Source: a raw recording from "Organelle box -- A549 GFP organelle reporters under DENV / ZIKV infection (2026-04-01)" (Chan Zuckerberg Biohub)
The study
Live A549 human lung adenocarcinoma cells, each well carrying one GFP-tagged organelle marker (SEC61B, TOMM20, EEA1 or CLTA), were imaged in 3D every 6 h on a spinning-disk confocal, in wells left uninfected or given Dengue or Zika virus.

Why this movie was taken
It is one field of well A3 (Dengue virus), one of 18 Dengue fields with this marker from wells A3 and A4; Zika and uninfected fields serve for comparison. Nobody chose it for what it shows. Left: GFP-SEC61B, marking endoplasmic reticulum, as a maximum projection that may not span the cells' whole depth. Right: label-free phase reconstructed from brightfield, one plane. No channel reports which cells are infected. There are four frames, at 0, 6, 12 and 18 h after the first; filming began a few hours after virus was added, at an unstated dose. Scale 0.352 µm per pixel. GFP is shown at fixed contrast with gamma 0.7, and the brightest parts can saturate. Bleaching, drift and focus were not further corrected. Cells can move, divide or detach unseen between frames.

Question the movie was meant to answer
Does the distribution or brightness of the ER marker, or the shape and number of cells, change over 18 h in a Dengue-exposed well, and if so how?

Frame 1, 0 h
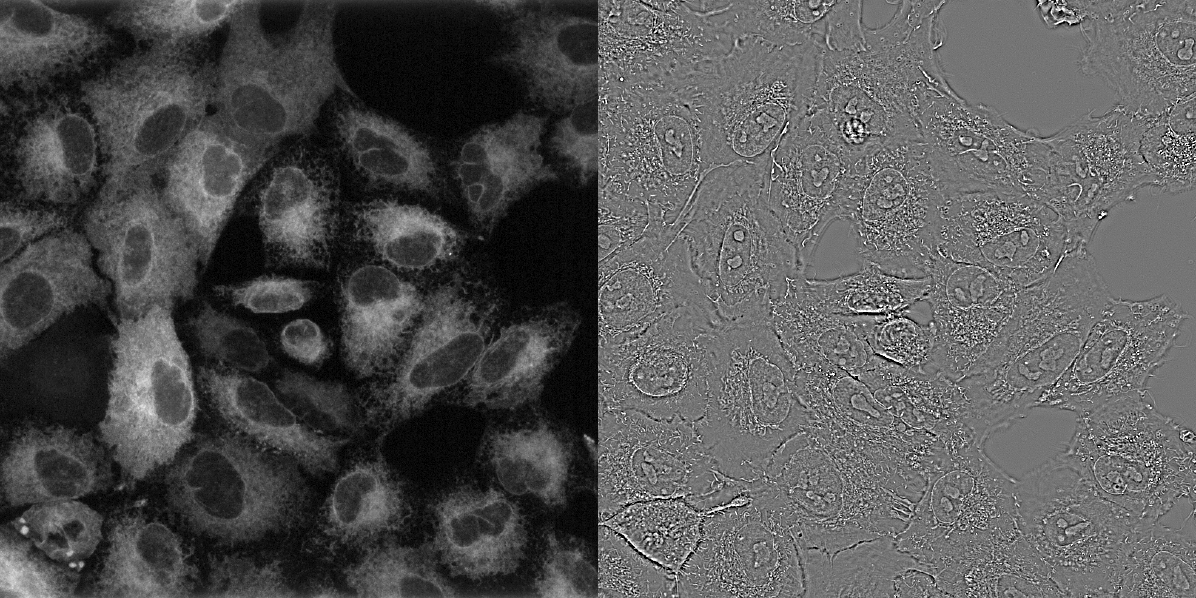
These A549 lung epithelial cells build their membrane and secretory proteins at the endoplasmic reticulum, a single membrane system running from the nuclear envelope through perinuclear sheets to peripheral tubules. SEC61B is a subunit of the Sec61 translocon, the channel that threads new proteins into that membrane. Dengue depends on the same machinery: from other work, its genome is translated at the ER into one polyprotein, its RNA is copied in pockets of ER membrane, and new virions bud into the lumen. The experiment asks whether hours of viral exposure rearrange this organelle or cost the well cells.

At this early stage most cells look healthy. They are spread flat in a nearly continuous layer with open gaps, and phase shows intact nuclei with clear nucleoli. SEC61B outlines the nuclear envelope, including folds in some nuclei, and thins into a lacy network at cell edges. Several cells already concentrate ER on one side of the nucleus, which uninfected cells also commonly do, so it does not identify infection. Marker level differs widely between neighbours, probably through unequal expression and cell thickness. Two small, compact cells near the centre could be recent daughters or poorly attached cells, and one near the lower-left edge carries bright SEC61B clumps, possibly from stress.

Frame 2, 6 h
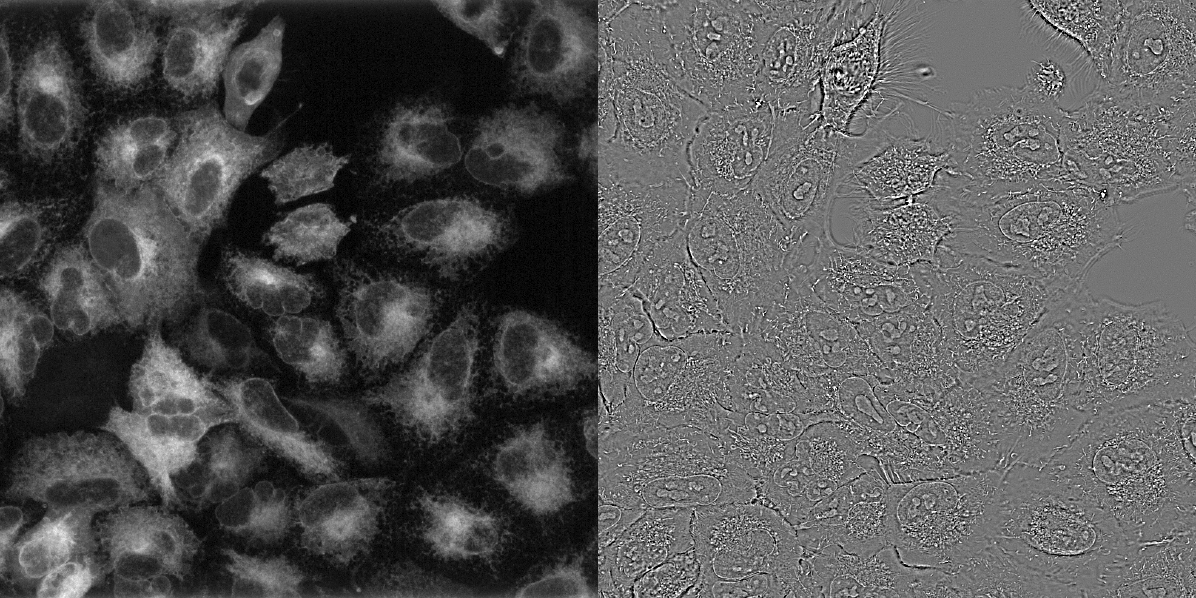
Over these 6 h the population is still dividing, with little sign of cell loss. The two compact cells near the centre have flattened into similar neighbours with lobed nuclei, which supports the earlier recent-daughter reading. Above them, two small, spiky-edged cells now lie side by side and are probably newer daughters respreading. The brightly labelled cell at left-centre appears to have been replaced by an equally bright pair, again with lobed nuclei. Lobes could form as the nuclear envelope reassembles from ER around separated chromosomes. They need not reflect infection: a few nuclei were already folded or divided into compartments at 0 h, and uninfected A549 fields with this marker also contain lobed nuclei. The lower-left cell with SEC61B clumps can no longer be recognised, so it may have recovered and respread or been lost.

At the upper gap, a broad, flat cell has probably contracted into a narrow one, leaving retraction fibres on the substrate. Its nucleus remains visible and SEC61B gathers in a crescent beside it; migration, early mitotic rounding or detachment could explain this.

Several cells show tighter juxtanuclear SEC61B with lacy peripheral tubules. That could suit early Dengue replication, but some uninfected fields show as much clustering at the same time, so ordinary ER polarity and respreading explain it equally well.

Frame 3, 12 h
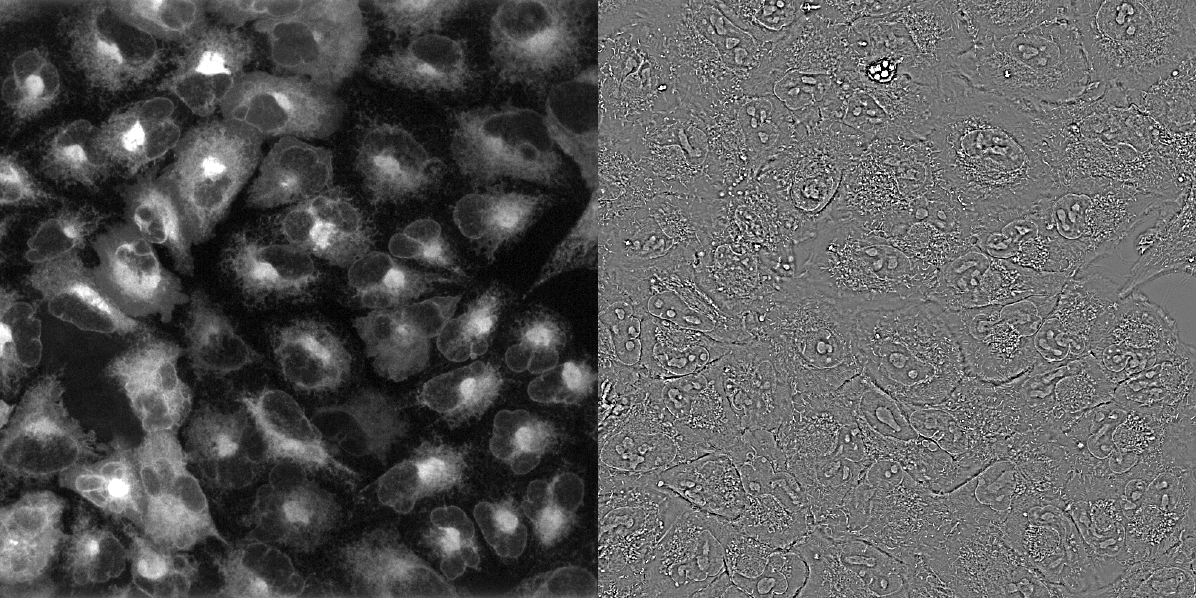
Many cells have now gathered ER membrane into a compact mass beside the nucleus, the clearest organelle change so far. Bright, locally concentrated SEC61B patches rise from about 13 at 6 h to about 40, typically near 40 µm² in area, and some saturate. They often sit in a nuclear indentation while lacy tubules persist at the periphery, so the network is concentrated locally rather than wholly collapsed. Uninfected fields carrying the same marker form almost no dense masses at this time, and a field from the second Dengue well forms them in step, so simple marker overexpression or crowding is a poor explanation. From other work, flaviviruses including Dengue draw ER into perinuclear replication compartments (PMC10754076), and perinuclear ER signal rises over about 20 h in Dengue-infected but not mock-infected cells (PMC9640912). Viral remodelling, or the ER stress it provokes, is therefore the likeliest cause, though infection is not reported cell by cell.

The response is uneven: the bright left-centre pair and a dim neighbour lack a compact mass, so marker level alone does not explain it. That pair's nuclei remain lobed and more cells now show lobes, so brief post-mitotic reassembly, suggested earlier, is not a sufficient explanation. In cells with a mass, the body may also dent the nucleus: Zika's juxtanuclear ER compartment bends the neighbouring nucleus into a bean shape (PMC8699624).

The layer is more crowded, with over 50 labelled cells against about 35 at 0 h, and the upper gap has filled through division, spreading or migration. The two spiky cells and the narrow, contracted one have probably flattened again. The refractile vesicle cluster at the upper edge was already there at 0 h, so it does not mark a new death, and no broad loss is visible.

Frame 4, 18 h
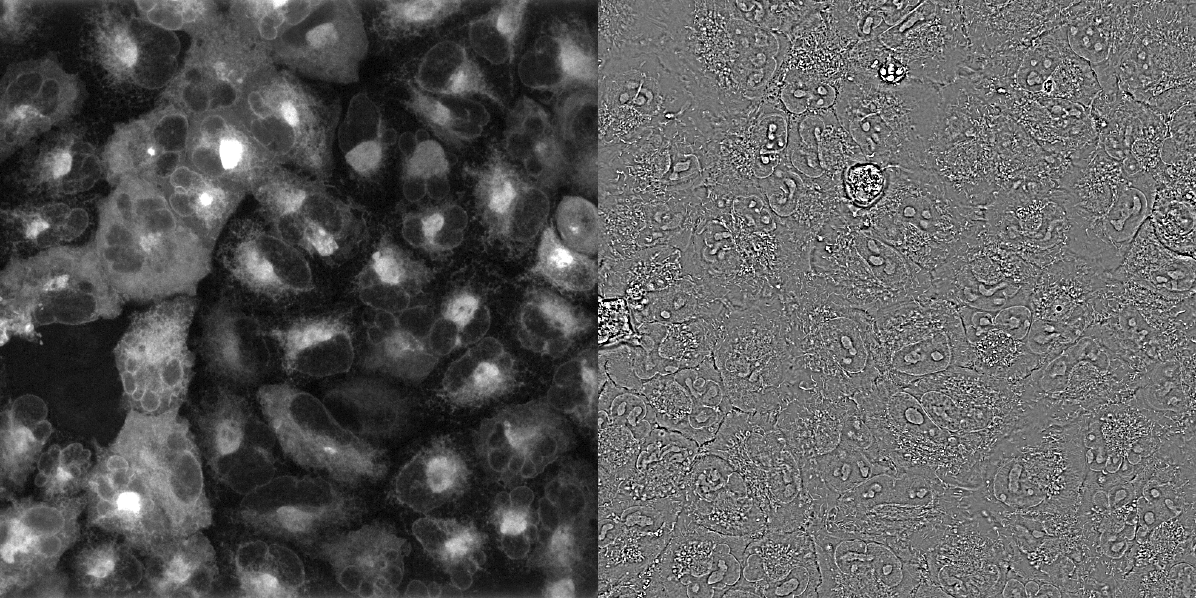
Across most of the layer, the ER remains gathered beside the nucleus, so the compact masses from 12 h are sustained rather than a passing fluctuation. They have reached a plateau: about 40 bright patches are present again, and they are no brighter or more extensive than 6 h ago. Fine peripheral tubules persist in many cells, but in two neighbours below the former upper gap SEC61B sits almost wholly in a sharply bounded body with little network around it, the most complete collapse seen here. Uninfected cells with this marker still keep a spread, lacy ER at this time, even where they have become crowded, so Dengue-driven remodelling fits better than membrane stacking caused by the marker alone.

Nuclear lobing has become more extreme: the upper cell of the bright left-centre pair still lacks a mass, yet its nucleus is divided into several SEC61B-rimmed compartments. Faulty mitosis leaving micronuclei or a weakened envelope could cause this, and pressure from an ER mass cannot in this cell. Two- and three-lobed nuclei also occur in uninfected fields, so only the many-compartment form is suggestive of a viral effect. Above this cell, a broad sheet of smooth, diffuse SEC61B holds several nuclear profiles without clear borders between them, which could mean cell fusion, failed cytokinesis or tightly overlapping cells.

Phase shows a few rounded, granular cells. SEC61B is clumped in one at the left edge, suggesting death there. The one in the upper middle has no matching SEC61B body, so it may be a dead cell that has lost the marker, or an unlabelled cell. One at the right edge holds even SEC61B and could be entering mitosis. The layer remains dense, so any loss is local.

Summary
The ER is one continuous membrane that wraps the nucleus and reaches the cell edge as tubules. SEC61B sits in the translocon that feeds it new protein, and Dengue is known to build its replication sites from this membrane. At 0 h the ER was spread broadly through most cells, denser near the nucleus and lacy at the edge; most nuclei were smooth ovals, with a few already folded or lobed. By 6 h small paired cells suggested ongoing division, more nuclei were lobed, and some cells held more ER beside the nucleus. By 12 h many cells had a compact, very bright SEC61B mass, often in a nuclear indentation, while peripheral tubules remained. At 18 h the masses persisted without growing further, a few were sharp-edged with little network left around them, and several nuclei appeared as clusters of SEC61B-rimmed compartments. The layer filled its gaps, and only a few cells rounded or clumped. Viral remodelling, with the ER stress it brings, best fits the ER change, because uninfected cells with the same marker do not show it.

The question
Yes: the ER marker and nuclear shape change, while the layer survives. Bright juxtanuclear SEC61B patches number about 4 at 0 h, 13 at 6 h, and 40 at both 12 and 18 h. The 6 h value is within the range of uninfected fields, so the distinct change falls between 6 and 12 h. Local brightness rises, but saturation and projection prevent a measure of total marker. Lobed nuclei go from a minority at 0 h to widespread at 12 and 18 h. Labelled cells rise from about 35 to over 50 by 12 h with little visible loss; migration could add to division. The comparison supports a link to Dengue: a field from the other Dengue well forms masses on the same schedule, while three uninfected fields from two wells and one Zika field form few or none. Infection of individual cells is still not reported, and a few fields are not a full statistical test.

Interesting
1. Nuclear lobing is only partly a Dengue feature. Some nuclei are lobed at 0 h, uninfected fields contain two- and three-lobed nuclei, and at 12 h some lobed nuclei have no compact ER mass, so a mass is not required. Nuclei split into many compartments are the more unusual form. Faulty mitosis, envelope stress or, in other cells, denting by the mass could contribute; Zika's ER compartment bends the nucleus into a bean shape (PMC8699624). Confidence is high for the shape and low for the cause. Test with a chromatin marker filmed every few minutes, lamin staining and lobe counts in uninfected controls.

2. The dense ER bodies at 12 and 18 h are probably virus-driven ER clusters. Dengue is reported to replicate in perinuclear main compartments of concentrated ER (PMC10754076), and in Zika- or West Nile-infected A549 cells modified ER gathers on one side of the nucleus at the microtubule-organising centre (PMC13288479). Marker-driven stacking alone is unlikely because uninfected cells lack the bodies, but the marker could exaggerate them. Confidence is high that they are ER-rich and moderate that Dengue causes them. Test with double-stranded RNA and NS3 staining, correlative electron microscopy and untagged infected cells. The left-hand area dark in SEC61B holds cells in phase, so weakly labelled or unlabelled neighbours offer an internal comparison.

3. The smooth SEC61B sheet at upper left spans several nuclei at 18 h, and could be fused cells, failed cytokinesis or overlap. Smooth-looking cells were already present at 0 h, so the texture alone is not a late effect. Confidence in fusion is low. Test with a membrane dye and mixed cells of two labels.

